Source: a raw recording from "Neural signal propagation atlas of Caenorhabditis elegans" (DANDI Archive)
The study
The authors activate single head neurons of C. elegans one at a time with light while imaging calcium across the head, to measure how activity passes between neurons and compare this with the anatomical wiring.

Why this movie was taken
It is an excerpt of one of many recordings collected for that map, not chosen for what it shows. An immobilized, awake L4 larva (worm 4, wild-type background, strain AML462) expresses nuclear GCaMP6s (brighter with more calcium) and the light-activated actuator GUR-3/PRDX-2 throughout its neurons. Small spots are neuronal nuclei; much larger blobs are probably not neurons. Left: fluorescence. Right: change relative to the first 7 s, orange up, blue down, each frame averaged with the one before. Two-photon pulses are aimed at I2R (7.3 to 7.8 s; ring 14% from left, 69% from top of each panel) and IL1 (38.0 to 38.5 s; 25%, 53%). The ring appears 3 s before a pulse and is red during it. Each frame is a maximum projection of about 25 planes, 2 per second, 0 to 58.49 s; depth is lost. No motion or bleaching correction: movement gives paired orange and blue edges, and a flash only during a pulse can be laser artefact. Scale not recorded; the view may be rotated or mirrored.

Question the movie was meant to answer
Does calcium change in the targeted neuron or in other neurons after each pulse, and if so where, when and in which direction?

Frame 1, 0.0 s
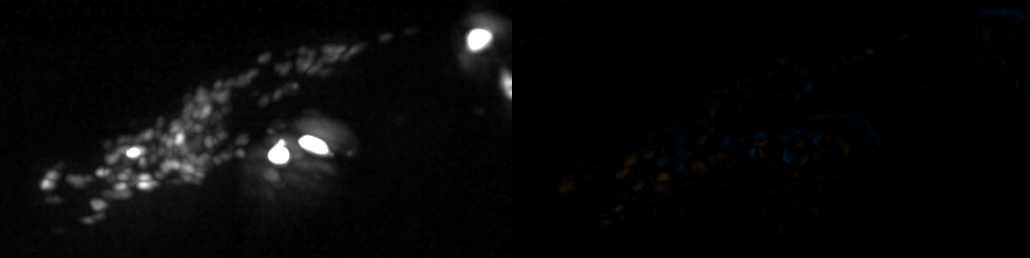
This is the head nervous system of a living, awake worm. Each small bright spot is a neuron's nucleus, and nuclear GCaMP6s brightens as calcium entering the active cell reaches it. The nuclei crowd into ganglia that in *C. elegans* surround the pharynx and nerve ring, and they thin into a chain that probably leads toward the ventral cord. The far larger, saturated bodies are probably not neurons.

Most worm neurons signal with graded voltage changes, passed on through chemical synapses, gap junctions and neuropeptides, so calcium can rise or fall in partner cells over seconds. The light pulse should use GUR-3/PRDX-2 to depolarize one cell at a time: first I2R, a pharyngeal neuron, whose type is known to use GUR-3 naturally to sense light and peroxide, then IL1, an inner labial neuron. Pharyngeal and somatic circuits share few wired links, so spread from I2R would be informative.

The network is now at its unstimulated baseline. Nuclei differ in brightness, reflecting reporter level as well as resting calcium. Several anterior nuclei sit slightly above their seven-second average and others slightly below. These weak, mixed differences could be spontaneous activity or small tissue shifts, and no coordinated response is visible.

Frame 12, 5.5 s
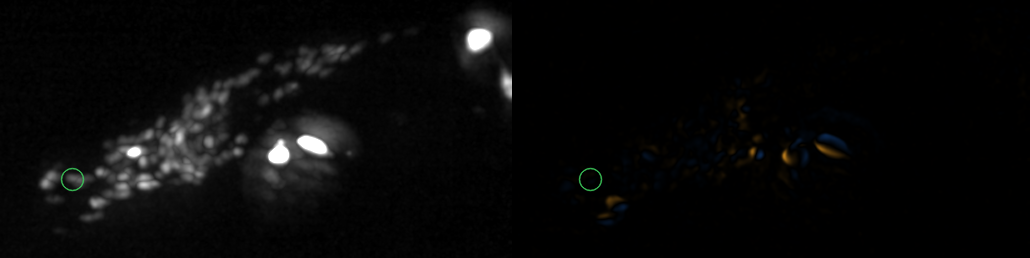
The worm's head is flexing slightly while its neurons stay near baseline. Tissue position is almost steady until about 4 s. The large, probably non-neuronal bodies are displaced most at 5.0 s and are nearly back by 5.5 s, when nuclei near the head tip are displaced most. Each gains signal along one edge and loses it along the opposite edge, which means they moved and did not gain calcium. The two groups move at different moments and in different directions, so the tissue is deforming, not just drifting as a block. A brief contraction of body-wall or pharyngeal muscle is the likely cause, since immobilization does not paralyse an awake animal, but the muscle itself is not imaged.

I2R is now marked but not yet stimulated, and its nucleus shows no clear change. Patchy gains among the ganglion nuclei are mixed with losses, so this shift could explain them. That also favours movement over spontaneous activity for the weak differences at 0.0 s.

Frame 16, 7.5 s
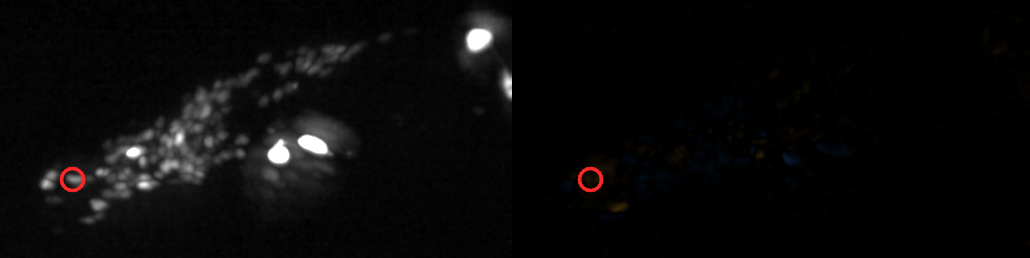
I2R is now being stimulated, and its nucleus is brighter than just before the pulse, so calcium may have started to rise in it. Neighbouring nuclei have returned to roughly the pattern they had at 6.0 s, but I2R is clearly brighter than it was then, so tissue shift alone explains this poorly. The frame falls within the pulse, however, so laser light could add to the signal. Calcium entry should outlast the pulse and probably keep building in the nucleus, whereas an artefact would vanish at once.

In the proposed mechanism, light acts through GUR-3 and the peroxiredoxin PRDX-2 to depolarize the cell, probably opening voltage-gated calcium channels.

No spread to other neurons is evident yet. The weak gains and losses elsewhere were already present before the pulse. The head has meanwhile largely relaxed, with the paired edges fading from 6.0 s, which fits the brief flexing described earlier.

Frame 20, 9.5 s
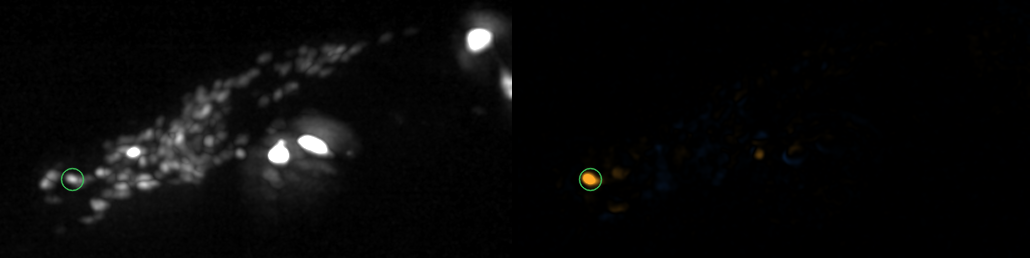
I2R has responded to its pulse with a real calcium rise. Its nucleus keeps brightening after the light ends, is strongest at 8.5 to 9.0 s at about three and a half times baseline, and by 9.5 s has lost nearly a third of that gain. It gains signal as a whole, with no matching loss along one side, so movement does not explain it. A faint haze around the target, probably pulse light carried over by frame averaging, is gone by 8.5 s while the nucleus stays bright. That settles the doubt at 7.5 s in favour of activation.

The delay probably combines GUR-3/PRDX-2 signalling, calcium entry, its spread into the nucleus and slow GCaMP6s binding. The dimming is probably early calcium clearance, because the head is nearly still.

No convincing spread is visible yet. A nucleus just behind I2R has gained roughly a quarter by 9.5 s without moving, which is only slightly more than it varied before the pulse. The small gain beside the large bodies predates the pulse. I2R's partners may be responding too weakly or too slowly to detect yet.

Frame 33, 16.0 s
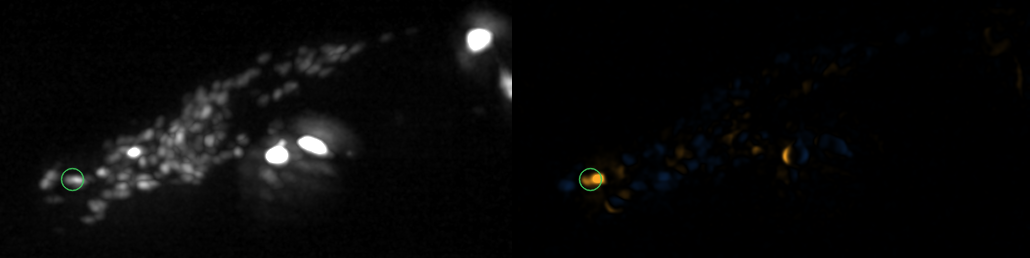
I2R's calcium is falling back, a nucleus just behind it has risen, and then a second cell beside it becomes active. I2R loses about three quarters of its gain by 13.0 s, with a brief partial recovery at 11.0 to 11.5 s, fitting calcium clearance plus the slow decay of GCaMP6s.

The nucleus just behind I2R, doubtful at 9.5 s, climbs from about 10 s and sits some 60 to 80% above baseline through most of 10.5 to 15.0 s without leaving its place. A calcium rise there is likely, beginning 2 to 3 s after the pulse. Nuclei at the head's edge and beside the large bodies also gain from about 10 s, but both had brightened around the 5 s flex, so movement or a motor-related input could explain them.

By about 13.5 s a separate source brightens on I2R's ganglion-facing side, reaching nearly four times baseline at 15.0 to 15.5 s. It lies about one nucleus away from I2R, whose weaker glow stays in place while the head is nearly still, so this is a different cell. It could be driven by delayed signalling from I2R, through synapses, gap junctions or neuropeptides, or be spontaneously active; one trial cannot decide. Overlapping depths mean it may not be a true neighbour. Brief flexing at 11.5 and 16.0 s explains most paired edges elsewhere.

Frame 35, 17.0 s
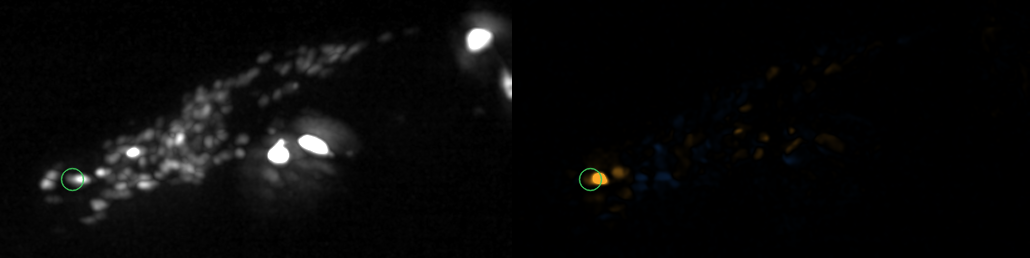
The second cell beside I2R is still gaining calcium, more than 9 s after the pulse. Its nucleus brightens through 16.5 s and stays high at 17.0 s, bright enough to saturate the recording, while the weaker glow at I2R itself fades further, as expected if I2R is still recovering. A rise this late and sustained does not look like a direct echo of the light. It could reflect slow signalling from I2R or the cell's own spontaneous activity.

The head relaxes between 16.5 and 17.0 s, and the paired edges on the large body largely disappear. The nucleus just behind I2R dimmed during the 16.0 s flex and is bright again across its whole area at 17.0 s, at roughly half above baseline. That is less than between 12 and 15 s, so its calcium is probably already declining. It rose before the second cell, so the two need not share one input, though their timing alone cannot exclude it.

Several ganglion nuclei farther back remain slightly below baseline. This could be mild inhibition or residual displacement, so I would not call it a response.

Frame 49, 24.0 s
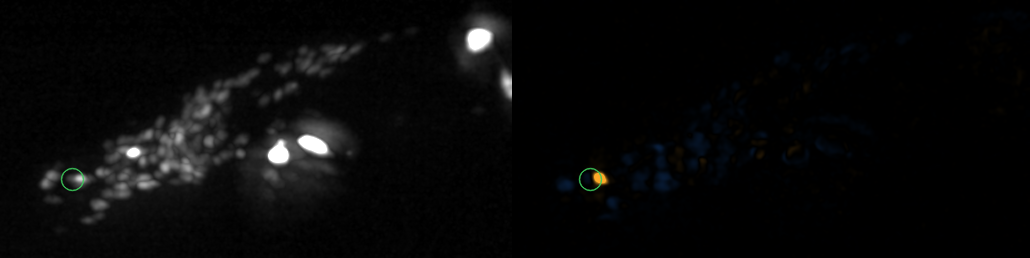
The second cell beside I2R is holding a long calcium plateau. Its nucleus stays roughly four times above baseline from 16.5 to 23.5 s, close to the recording's ceiling, and only starts to ease at 24.0 s, almost 17 s after the pulse. GCaMP6s would have decayed well within this time after one brief event, so calcium entry probably continues throughout. Because the signal saturates, small changes along the plateau cannot be read.

I2R itself is back near baseline by about 19 s, and the nucleus just behind it by about 22 s, while the second cell stays high. Whatever drove those two was briefer.

Slight losses now appear in a subset of nuclei, at the head tip and in the ganglia. Bleaching should dim all nuclei alike, and many others are unchanged, so slow displacement in depth or falling calcium fits better. One isolated nucleus in the chain toward the ventral cord is about 20% below baseline, dimming smoothly and across its whole area since about 16 to 20 s without moving. It may be a neuron becoming quieter, but the start is too late and gradual to tie to I2R.

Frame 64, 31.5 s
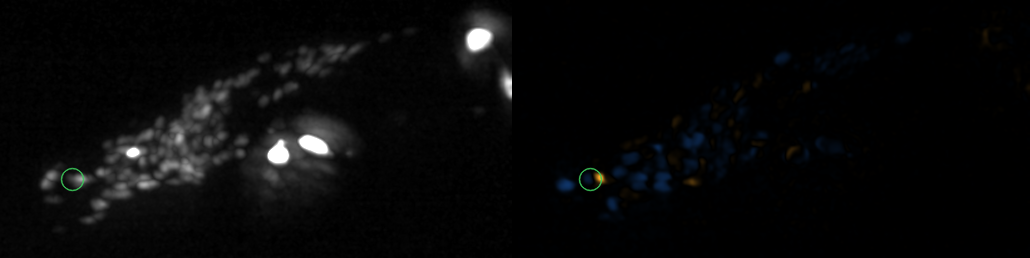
The second cell beside I2R is coming to the end of its long activation. Its calcium signal stays high through about 26.5 s, steps down to about three times baseline from 27.5 to 30.0 s, and is only about double by 31.5 s, 24 s after the pulse. Calcium entry has probably slowed or stopped, letting pumps clear the cell. The decline is too slow to be GCaMP6s decay alone.

I2R's own site is now below baseline, next to the remaining gain. The two do not look like one displaced nucleus: nuclei around them have hardly moved, and several nuclei at the head tip and in the ganglion have dimmed by as much as I2R's site.

These losses deepen in about ten nuclei, mostly across whole nuclei, while many others barely change. That unevenness argues against bleaching as the main cause. Slow movement through depth could do it, or some neurons may be quieting. The isolated nucleus toward the ventral cord has now lost about 40% of its signal, in a smooth decline that favours falling calcium. One ganglion nucleus gains weakly by 31.5 s, but its thin, edge-like shape favours movement.

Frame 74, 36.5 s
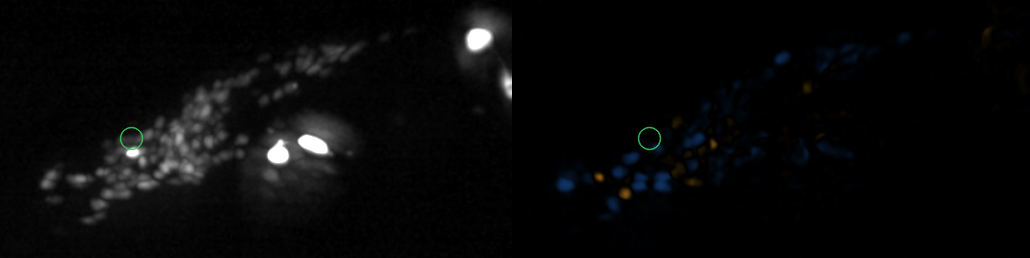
The second cell beside I2R is close to the end of its activation, about 29 s after the pulse. Its calcium signal rebounds slightly at 32.5 to 33.0 s, dips at 34.0 s, partly recovers at 35.0 s, then shrinks by 36.5 s to about half above baseline. Movement probably adds to these swings, because the head shifts briefly near 34.5 to 35.0 s, when the large body shows paired edges. The loss at I2R's own site persists while the neighbouring gain shrinks, so the two are not simply one displaced nucleus.

A nucleus a short way behind I2R gains signal unevenly from 32.5 s and is clearest at 36.5 s, across its whole area. It may be spontaneously active, but its dip at 34.0 s matches the second cell's, so a depth shift remains possible.

IL1 is now marked but not yet stimulated, and it shows no gain. Losses elsewhere persist without spreading to more nuclei, while the isolated nucleus toward the ventral cord keeps dimming and has lost over half its signal. IL1's pulse will therefore start from a network in which a subset of nuclei is dimmed.

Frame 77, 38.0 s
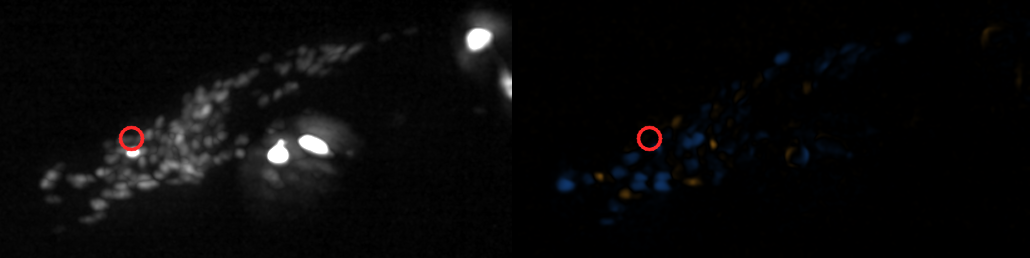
IL1's pulse is only just beginning, and the cell shows no clear calcium rise yet. Its site matches the preceding second, including a weak loss at the ganglion-facing edge that predates the light. This says little about whether stimulation worked: the 38.0 s frame catches the start of the pulse, averaging with the previous frame dilutes any new signal, and I2R needed about a second to peak. A very bright nucleus overlapping the edge of the target looks unchanged, but could mask a small change if its signal is saturated.

The remnant in the second cell beside I2R and the gain in the nucleus a short way behind it hold through 37.5 s, then weaken together at 38.0 s, as does a nucleus deeper in the ganglion. Because the large body shows paired edges from 37.0 s, a slight head movement explains this shared dip better than synchronous calcium clearance. The persistent losses elsewhere are stable, so the network has not visibly reacted to the light.

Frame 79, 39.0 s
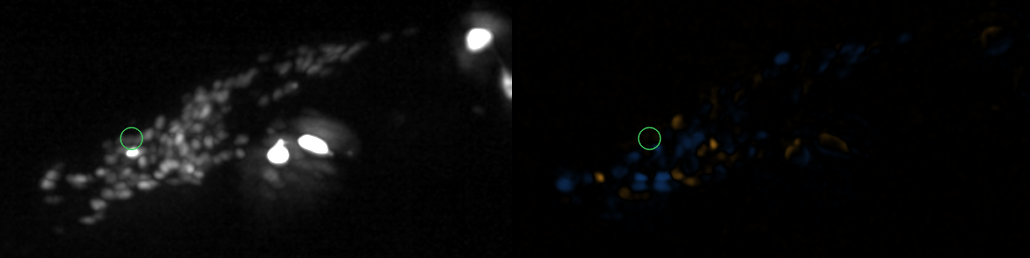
IL1 still shows no convincing calcium rise about a second after its pulse began, when I2R was already near its peak. A faint glow inside and around the target at 38.5 s has almost gone by 39.0 s, so it is more likely pulse light than calcium entry. IL1 may be responding slowly or weakly, or the light may have activated it poorly. The saturated neighbour could also hide a small change.

A nucleus just behind IL1 gains signal more strongly and over a broader area by 39.0 s. Its gain began before the pulse, so the timing only hints at a response. The head is still shifting: the large bodies gain along their edges, and the nucleus a short way behind I2R dims at 38.5 s and then brightens again. That reversal favours movement through depth over calcium clearance. Another nucleus farther back brightens beside persistently dim ones, which displacement could also explain.

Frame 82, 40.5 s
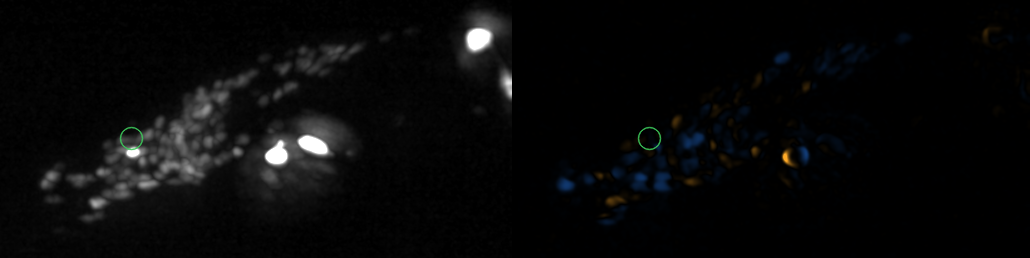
IL1 still shows no calcium rise 2.5 s after its pulse began, past the delay at which I2R peaked. The target stays near baseline through 40.5 s. Weak or failed activation is possible, but so is a slow response: in another worm of this data set, two targeted nuclei began to brighten only about 2.5 s after their pulses. The saturated neighbour could also still hide a small signal.

The head is deforming again, and no network response is evident. From 39.5 s the large body nearest the ganglion moves toward the head, gaining on its leading edge and losing on the opposite one, while the large body beside it barely shifts. Muscle contraction probably causes this local strain. Nuclei near the head tip develop paired gains and losses too, and a nucleus between the ganglion and the large body brightens in step, so its gain may be positional. It had also brightened around the earlier flexes.

The nucleus just behind IL1 holds its gain until 39.5 s, then dims, which gives little support for the response suggested at 39.0 s. The remnant beside I2R and the gain a short way behind it both fade by 40.0 s, through calcium clearance, displacement or both.

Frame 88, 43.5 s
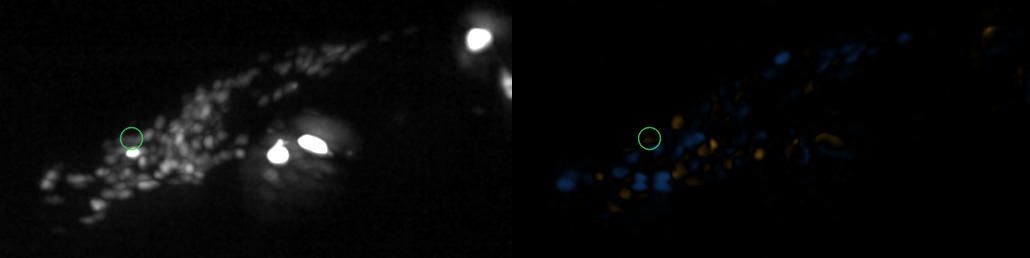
IL1 still shows no clear response 5.5 s after its pulse began. A very faint gain appears at its site around 42.5 to 43.5 s, but it is much weaker and later than I2R's response. It could be a weak calcium rise, displacement or spill from the saturated neighbour.

The head partly relaxes at 41.5 s, flexes slightly again at 42.0 to 42.5 s, then settles, judging by the paired edges on the large body nearest the ganglion. The nucleus between that body and the ganglion nevertheless keeps its gain throughout, and is still raised at 43.5 s. My positional explanation at 40.5 s now looks less sufficient, and calcium may really be elevated there, probably spontaneously or through a late network influence.

The nucleus just behind IL1 also stays raised, though its gain predates the pulse. Several mid-ganglion nuclei brighten at 43.0 to 43.5 s, but the second large body gains along one edge at the same time, so movement remains possible. The persistently dim nuclei change little.

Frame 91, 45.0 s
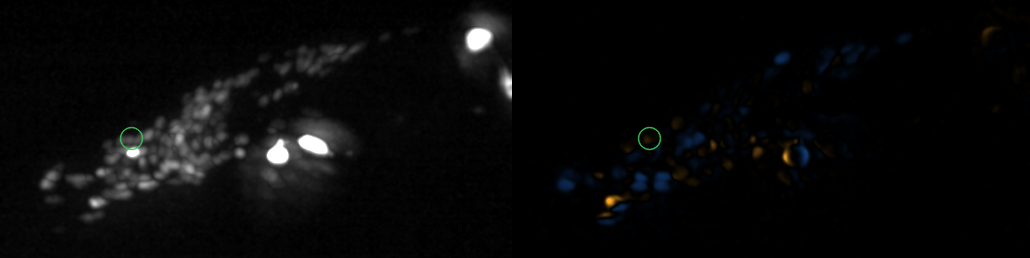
The head is flexing again, and IL1's faint gain persists without clearly growing 7 s after its pulse. It survives this flex, so a very weak, slow calcium rise in IL1 remains possible, although spill from the saturated neighbour would look similar. The nucleus just behind IL1 fades from 43.5 to 45.0 s, so there is still no good evidence of spread.

The large body nearest the ganglion moves toward the head at 44.0 to 44.5 s and is largely back by 45.0 s, while the second body shifts in another direction and returns sooner. This uneven strain probably reflects local muscle contraction. The nucleus between the ganglion and the large body smears during the flex, then becomes compact again and remains raised, which modestly favours elevated calcium.

Near the head tip, a nucleus along the head's edge brightens from 44.0 s and is over half above baseline at its brightest point by 45.0 s. The nucleus and its neighbours are displaced, giving striped gains and losses, but the signal summed over the whole nucleus also rises by about a third, which a sideways shift alone would not do. A spontaneous calcium rise is therefore likely there, possibly linked to the movement.

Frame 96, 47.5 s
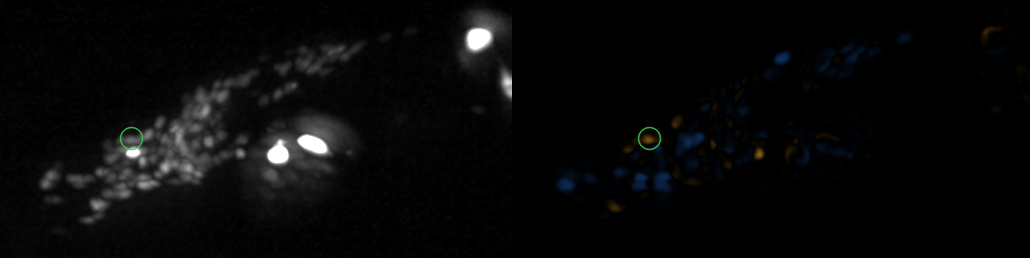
IL1's site now shows a clearer gain, so calcium is probably rising there. The gain strengthens from 45.0 to 46.0 s, dips slightly, and recovers by 47.5 s, 9.5 s after the pulse began. It is compact, centred in the target and separate from the saturated neighbour, which has not moved toward it, so the spill I suggested at 45.0 s now looks less likely.

The rise comes far later than I2R's. It could be a delayed light response, network input or spontaneous activity. IL1 neurons are thought to be mechanosensory, and removing them impairs head withdrawal (PMC4281349), so the flex at 44 to 45 s might also have contributed. The nucleus just behind IL1 shows similar small swings, so depth shift may add to both.

As the head relaxes, the head-edge nucleus returns to its place and the neighbouring stripes vanish by 46.5 s, yet it stays bright, about 60% above baseline at 46.0 s, and loses about half of that by 47.5 s. A brief calcium rise that outlasts the flex explains this better than displacement. The nucleus between the ganglion and the large body stays compact and raised through this relaxation, supporting elevated calcium.

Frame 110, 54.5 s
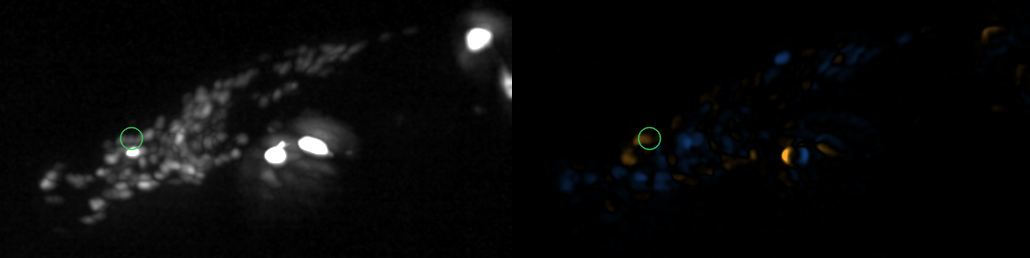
IL1's site keeps gaining signal slowly before easing. Its gain grows from about 70% above baseline at 48 s to about double baseline at 52.0 to 52.5 s, with a dip at 51.0 s, and is back to about two thirds above baseline by 54.5 s. The nucleus just behind IL1 and the one between the ganglion and the large body share the 51.0 s dip, so movement adds swings. The nucleus behind IL1 does not share the climb, however, so a slow calcium rise at the target remains likely, although the site is dim and small changes count heavily. From about 51 s the gain also extends toward the head, while the saturated neighbour stays put. An adjacent headward nucleus may be brightening too, so the signal cannot be given wholly to IL1.

At 54.5 s the head flexes strongly: the large body nearest the ganglion moves toward the head, and the nucleus beside it loses much of its gain and smears. That nucleus may still have raised calcium, but position clearly affects its signal. A site between IL1 and the head tip gains from about 52 s and is clearest during this flex, so displacement could explain it. Mid-ganglion losses persist, with no evidence of a coordinated network response.

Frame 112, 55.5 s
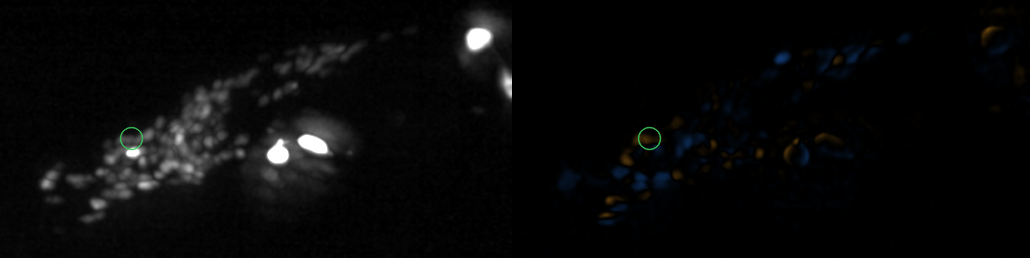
The head is relaxing from its strong flex, and IL1's site keeps a gain of somewhat over half above baseline 17.5 s after its pulse began. The large body nearest the ganglion moves back, and its paired edges fade sharply by 55.5 s. IL1's gain still lies toward the head-tip side of the target after the body has returned, as it did before the flex, so the flex alone did not displace it. A modest calcium rise in IL1 or an adjacent nucleus could underlie this, but it is too late and variable to attribute to the light.

The nucleus between the ganglion and the large body becomes compact and raised again, as it did after earlier flexes. That recovery favours elevated calcium there, with movement only distorting it. The gain between IL1 and the head tip shrinks but survives, so displacement may explain only part of it.

Head-edge nuclei develop paired gains and losses from 55.0 s, so the front of the head is still deforming while the region behind relaxes. Mid-ganglion losses weaken slightly. Bleaching cannot reverse, so part of those losses must come from movement or calcium, and no coordinated neural response appears.

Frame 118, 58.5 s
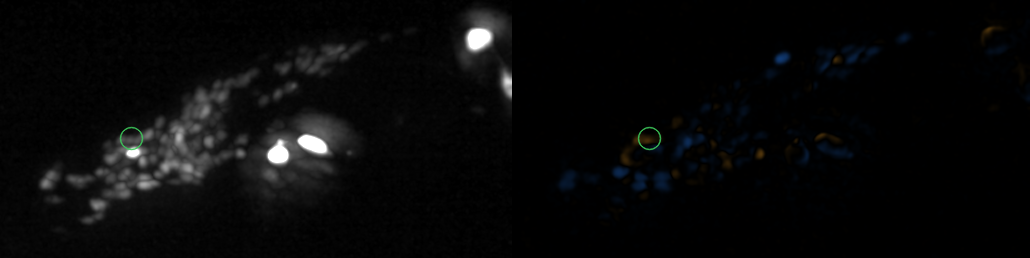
IL1's site ends the recording about half above baseline, 20.5 s after its pulse, still with no rise that the light clearly explains. Its gain is strongest at 56.5 to 57.0 s, as the head flexes briefly, and then settles to its earlier level, so movement adds to whatever calcium change is there. The gain between IL1 and the head tip swells in the same flex and ends as a crescent beside IL1, which favours displacement over activity.

The nucleus between the ganglion and the large body also brightens in that flex, but stays compact and raised as the body nearest it settles, so elevated calcium remains plausible. The isolated nucleus toward the ventral cord ends about 80% below baseline after a smooth fall that began around 16 to 20 s and ignored every flex and IL1's pulse. A real calcium fall, or slow loss from the imaged depth, explains this better than bleaching.

Overall, I2R's response is convincing and IL1's is not. The earlier rise just behind I2R and the late activity beside it are the best candidates for spread, though one trial cannot separate them from spontaneous firing.

